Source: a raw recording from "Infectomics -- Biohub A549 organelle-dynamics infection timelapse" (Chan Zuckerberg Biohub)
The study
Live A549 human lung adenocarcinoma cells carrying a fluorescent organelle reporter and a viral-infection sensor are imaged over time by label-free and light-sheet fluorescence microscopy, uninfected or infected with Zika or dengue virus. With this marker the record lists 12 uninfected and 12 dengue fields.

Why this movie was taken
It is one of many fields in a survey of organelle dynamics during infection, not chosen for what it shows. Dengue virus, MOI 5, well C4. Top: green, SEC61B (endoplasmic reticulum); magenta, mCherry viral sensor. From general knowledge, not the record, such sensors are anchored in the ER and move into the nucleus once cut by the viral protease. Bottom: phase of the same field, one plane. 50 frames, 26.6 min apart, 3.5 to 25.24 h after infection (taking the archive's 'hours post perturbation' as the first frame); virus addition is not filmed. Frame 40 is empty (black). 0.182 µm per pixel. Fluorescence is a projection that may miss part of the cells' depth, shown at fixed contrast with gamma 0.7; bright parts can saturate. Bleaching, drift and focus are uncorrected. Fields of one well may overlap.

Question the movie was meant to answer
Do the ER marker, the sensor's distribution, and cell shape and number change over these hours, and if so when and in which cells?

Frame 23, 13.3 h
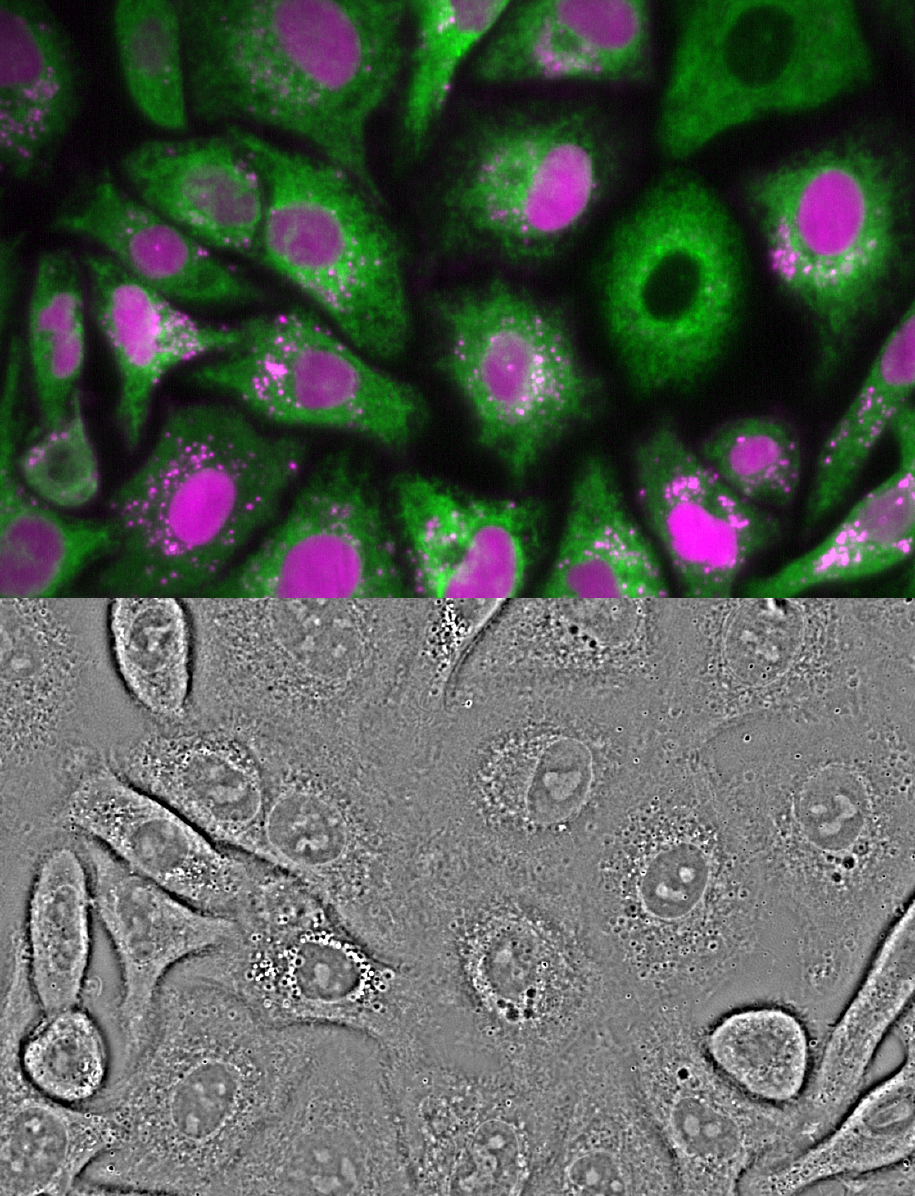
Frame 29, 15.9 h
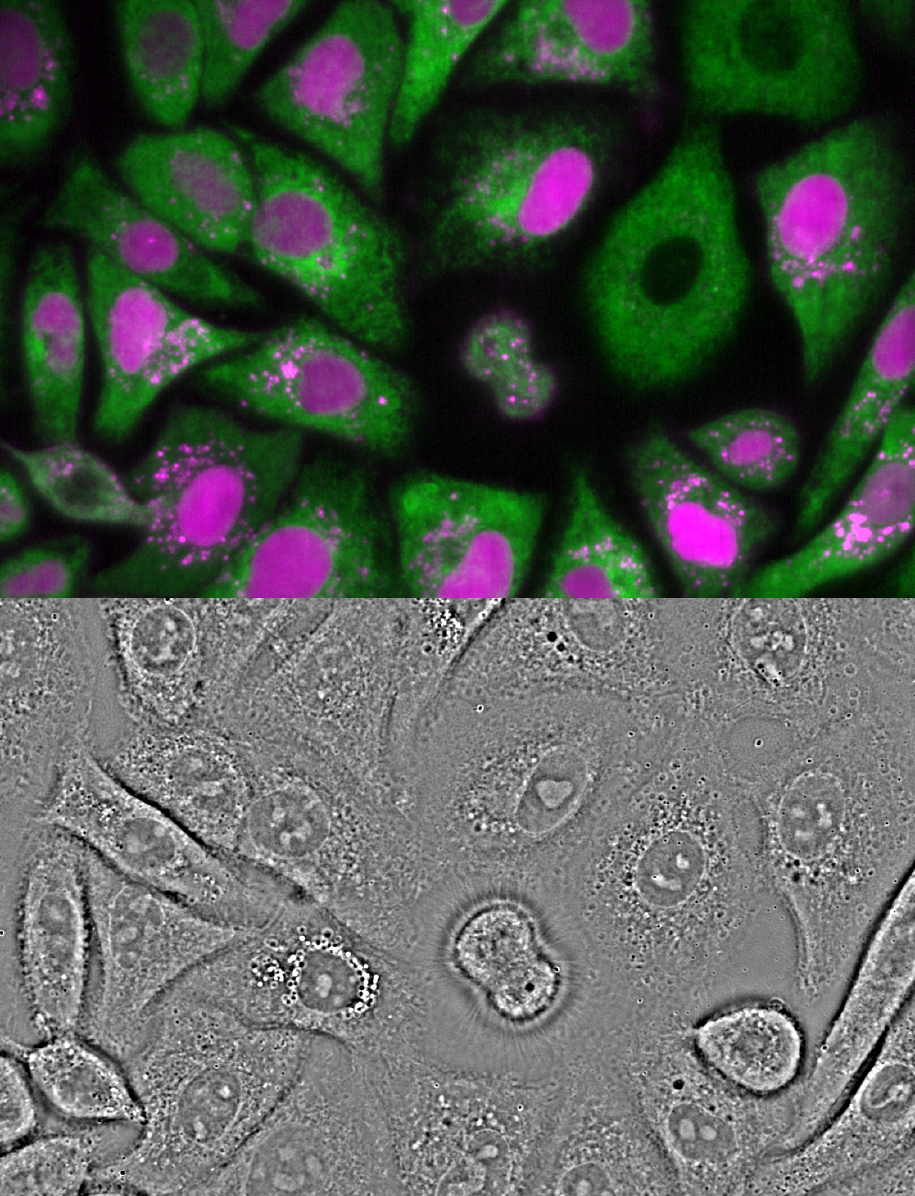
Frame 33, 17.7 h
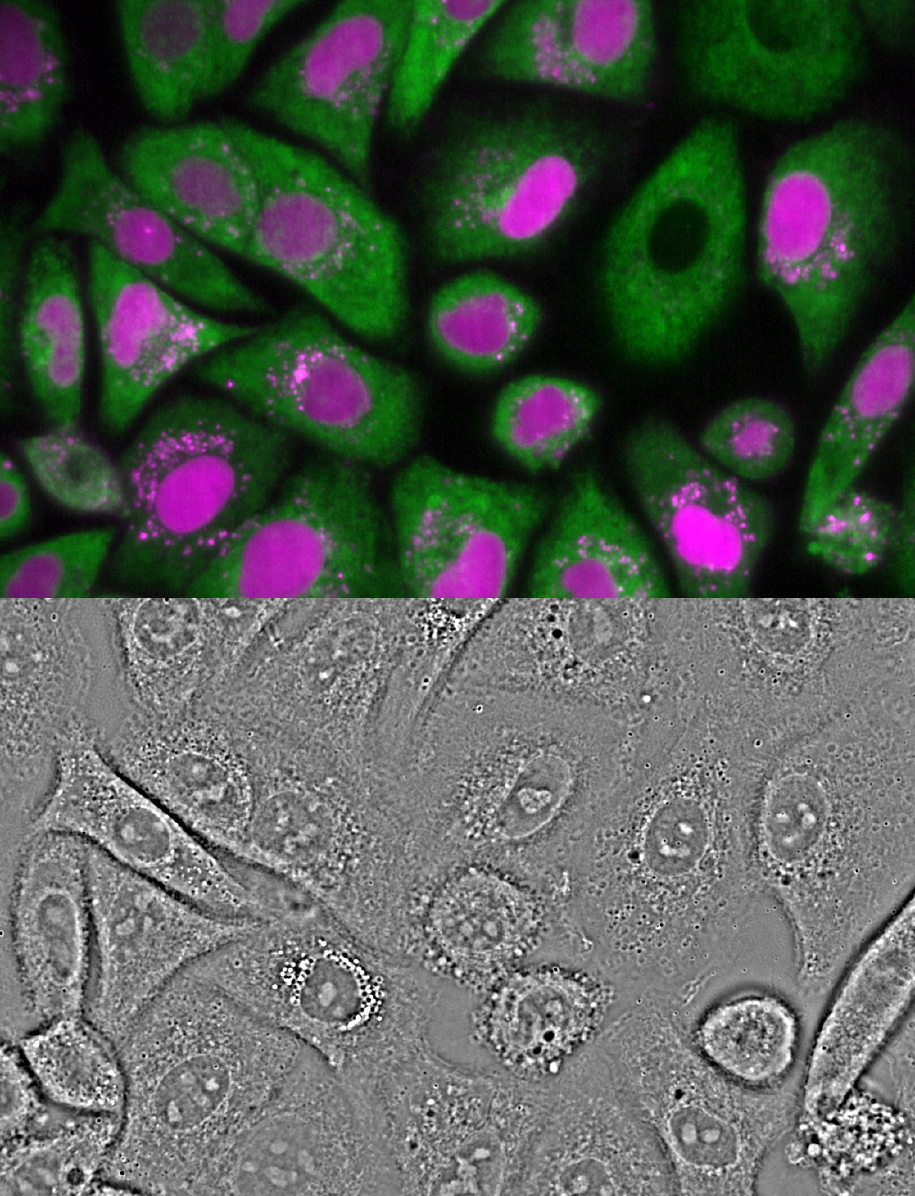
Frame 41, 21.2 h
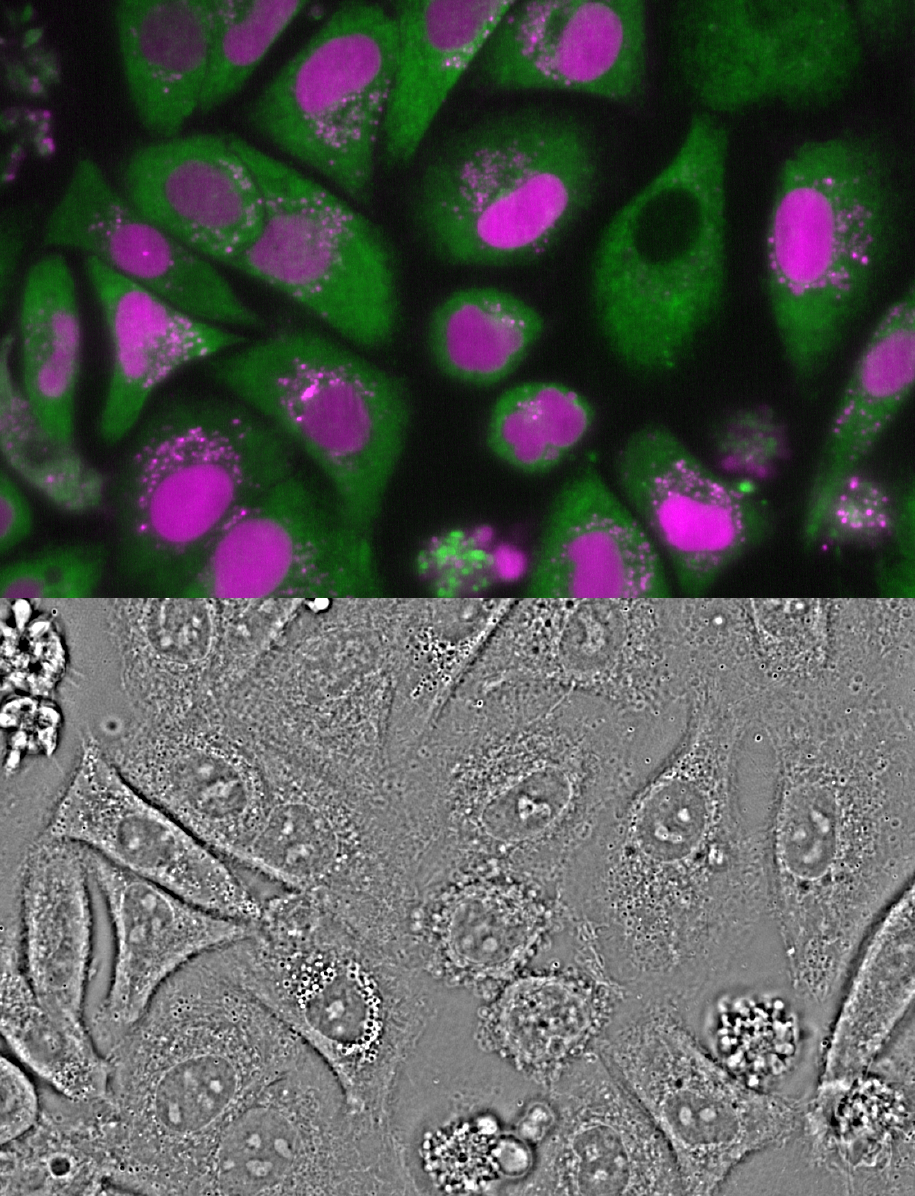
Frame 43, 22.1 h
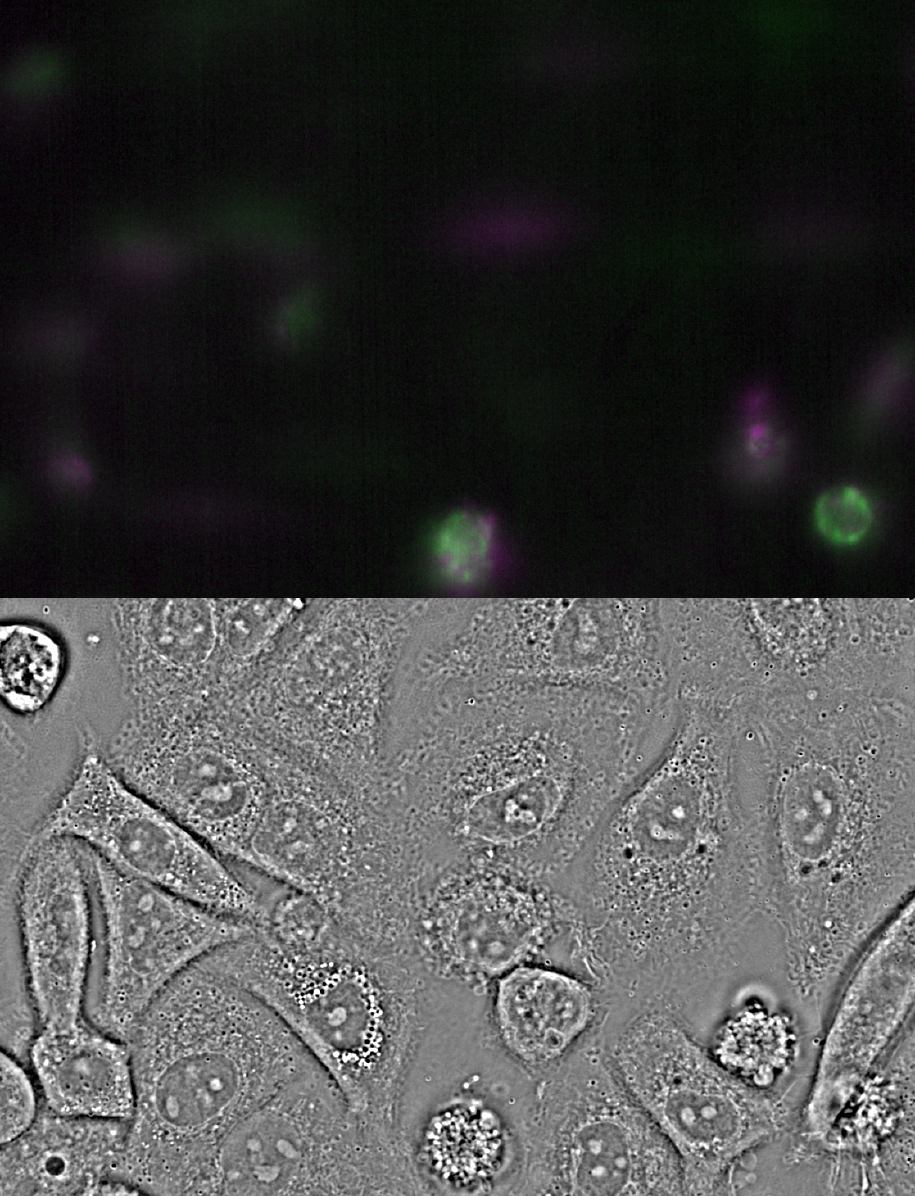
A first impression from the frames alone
The central cell retracts about 3 h before mitosis, and both daughters stay compact, blebbing and lobed-nucleated for about 9 h. Seen: the mother, broad at 10.2 h, draws in to a small spiky-edged cell by 12.8-15.0 h while still interphase, then divides at 15.5-16.4 h. Both daughters keep small footprints and indented or lobed nuclei with puncta and SEC61B in the indentation to 25.2 h, and their blebbing comes and goes. The left-hand cell's daughters flatten soon in the same field. Inference: the spreading defect probably began in the mother, before division, so it may be an adhesion or cortical problem inherited by both daughters and not a failure of mitotic exit alone. The notes record the daughters but not the mother's earlier contraction.

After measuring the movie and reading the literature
Dividing dengue cell yields small blebbing daughters
In 1 of 7 divisions followed in dengue-exposed wells, against 0 of 7 uninfected, both daughters stayed small and covered in blebs for 7 to 9 hours; the shrinkage claimed for the mother beforehand is mostly shared by neighbours that were not dividing.

The test that mattered most for the first reader's inference came out against it. Three neighbours that never divided shrank with the mother between frames 18 and 25 (r=0.79) while the whole field's ER footprint narrowed. A change in focus or projection plus dimming could have produced most of her 'contraction'. She was back to 600 µm² in the frame before rounding. About 8% extra shrinkage remains on average, up to 15% in one frame, and phase shows bare substrate beside her. Uninfected cells dismantle adhesions hours before mitosis, so even this needs no virus. 

The daughters are real. From the first frames after division both carry a fringe of blebs. The lower stays near 265 µm² to the end, losing and regaining its blebs. The upper holds near 280-315 µm² for about 7 h, then loses its blebs and spreads to about 350 µm², a recovery the original description missed. Projection does not explain the blebs, which are seen in single-plane phase, and at frames 44-45 one sister has them while the other does not in the same plane. Their small size is less remarkable: together they roughly match the mother's footprint, and one daughter of the left-hand division measured as small (contours unviewed). Nuclear lobing is visible, but its solidity overlaps that of other nuclei, and a fold could look like a lobe in projection.

Among divisions followed for about two hours or more, 1 of 7 in dengue wells and 0 of 7 uninfected showed sustained blebbing of both daughters. This does not separate the conditions. In one uninfected division both daughters also stayed compact for five to six hours, without lasting blebs. Three cells not seen to divide, in the two other dengue movies, bled similar rims at overlapping times, and none was noticed in the two uninfected movies. These scores were by eye and unblinded.

My reading, which is inference, is that the sisters entered a reversible contraction and blebbing that other cells in these wells also show, with division perhaps the trigger. The nearest paper opened describes reversible blebbing in vaccinia infection and calls contraction and blebbing frequent in viral cytopathic effects. What is left as new is a single case in which it starts at division in both sisters. No cause was tested. An adhesion defect inherited from the mother is not supported. Blinded scoring of all 24 fields, and DNA, actin and adhesion labels in new material, would show whether division matters.

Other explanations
1. Apparent pre-mitotic contraction is mainly focus/projection and dimming, about 65%. For: r=0.79 with neighbours, rebound at f26-27. Against: 8% average residual, phase gap.
2. The residual is ordinary G2 adhesion loss, about 25% as its cause. For: adhesion complexes disassemble hours before mitosis in uninfected cells. Against: no adhesion marker; that paper scored adhesion area, not spread area.
3. Ordinary slow-spreading daughters, about 20% for compactness alone. For: uninfected B4_000001, f25, compact mother with round daughters still compact at about f37-40, 5-6 h later; another uninfected daughter is rough-surfaced at f44 and smooth by f46. Against: no sustained blebs; that mother was always compact and in a crowded cluster.
4. Defective mitosis (mis-segregation or persistent cortical myosin), about 15%. For: lobed-looking nuclei, immediate blebbing. Against: bipolar division into two fairly similar daughters; solidity overlaps; no DNA label.
5. Adhesion/cortical defect inherited from the mother, about 6%. For: small residual shrinkage. Against: neighbours shrank too, she rebounded at f27, the upper daughter recovered, n=1.

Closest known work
Nearest opened: PMC5425256: vaccinia causes contraction and blebbing then re-spreading, and says contraction/blebbing is frequent in many viral cytopathic effects. Same: reversible blebbing of infected cells. Differs: vaccinia, hours after entry, not tied to division. Left as new: only that here it begins at division in both sisters of one dengue-exposed cell.
PMC6122981 (opened): adhesion loss in G2, hours before mitosis. Same: pre-mitotic loosening. Differs: uninfected, adhesion stain.
PMC5180086 (opened): Zika causes abnormal mitoses and progeny death in neural progenitors. Differs: chromosome phenotypes; passages read do not score spreading or blebbing.
PMC7614879 (opened): re-spreading into the mother's footprint; Ras speeds it up. Differs: opposite direction, uninfected.
PMC9640912 (opened): live ER plus cleavable sensor in dengue-infected U2OS; passages retrieved report no division or blebbing.
PMC10165398 (not opened, abstract): interphase rounding after partial adhesion loss.

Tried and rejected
Radial-profile cell extent discarded: centres drifted and neighbour areas disagreed with viewed contours; its mother/neighbour ratio did fall after f18, but from an unusable baseline. Watershed of the mother at f1-12 discarded: the dark nucleus splits the cell. Phase variance in a ring as a bleb index rejected: the mother's ordinary cytoplasm gave 33-41, like the blebbing daughters' 33-45. Automated control-daughter areas jump between cells and were not viewed as contours; the compact uninfected pair read about 200-270 µm² when tracked, smaller than the dengue pair, which would go against unusual compactness. Centre uninfected daughters read about 350-500 rising to 570-700, which would go for it. Neither is relied on. The greenR track fails from f27 and was excluded. Frames 43, 47, 49 are out of focus in fluorescence and frame 40 is empty. The last B2 view returned no picture.

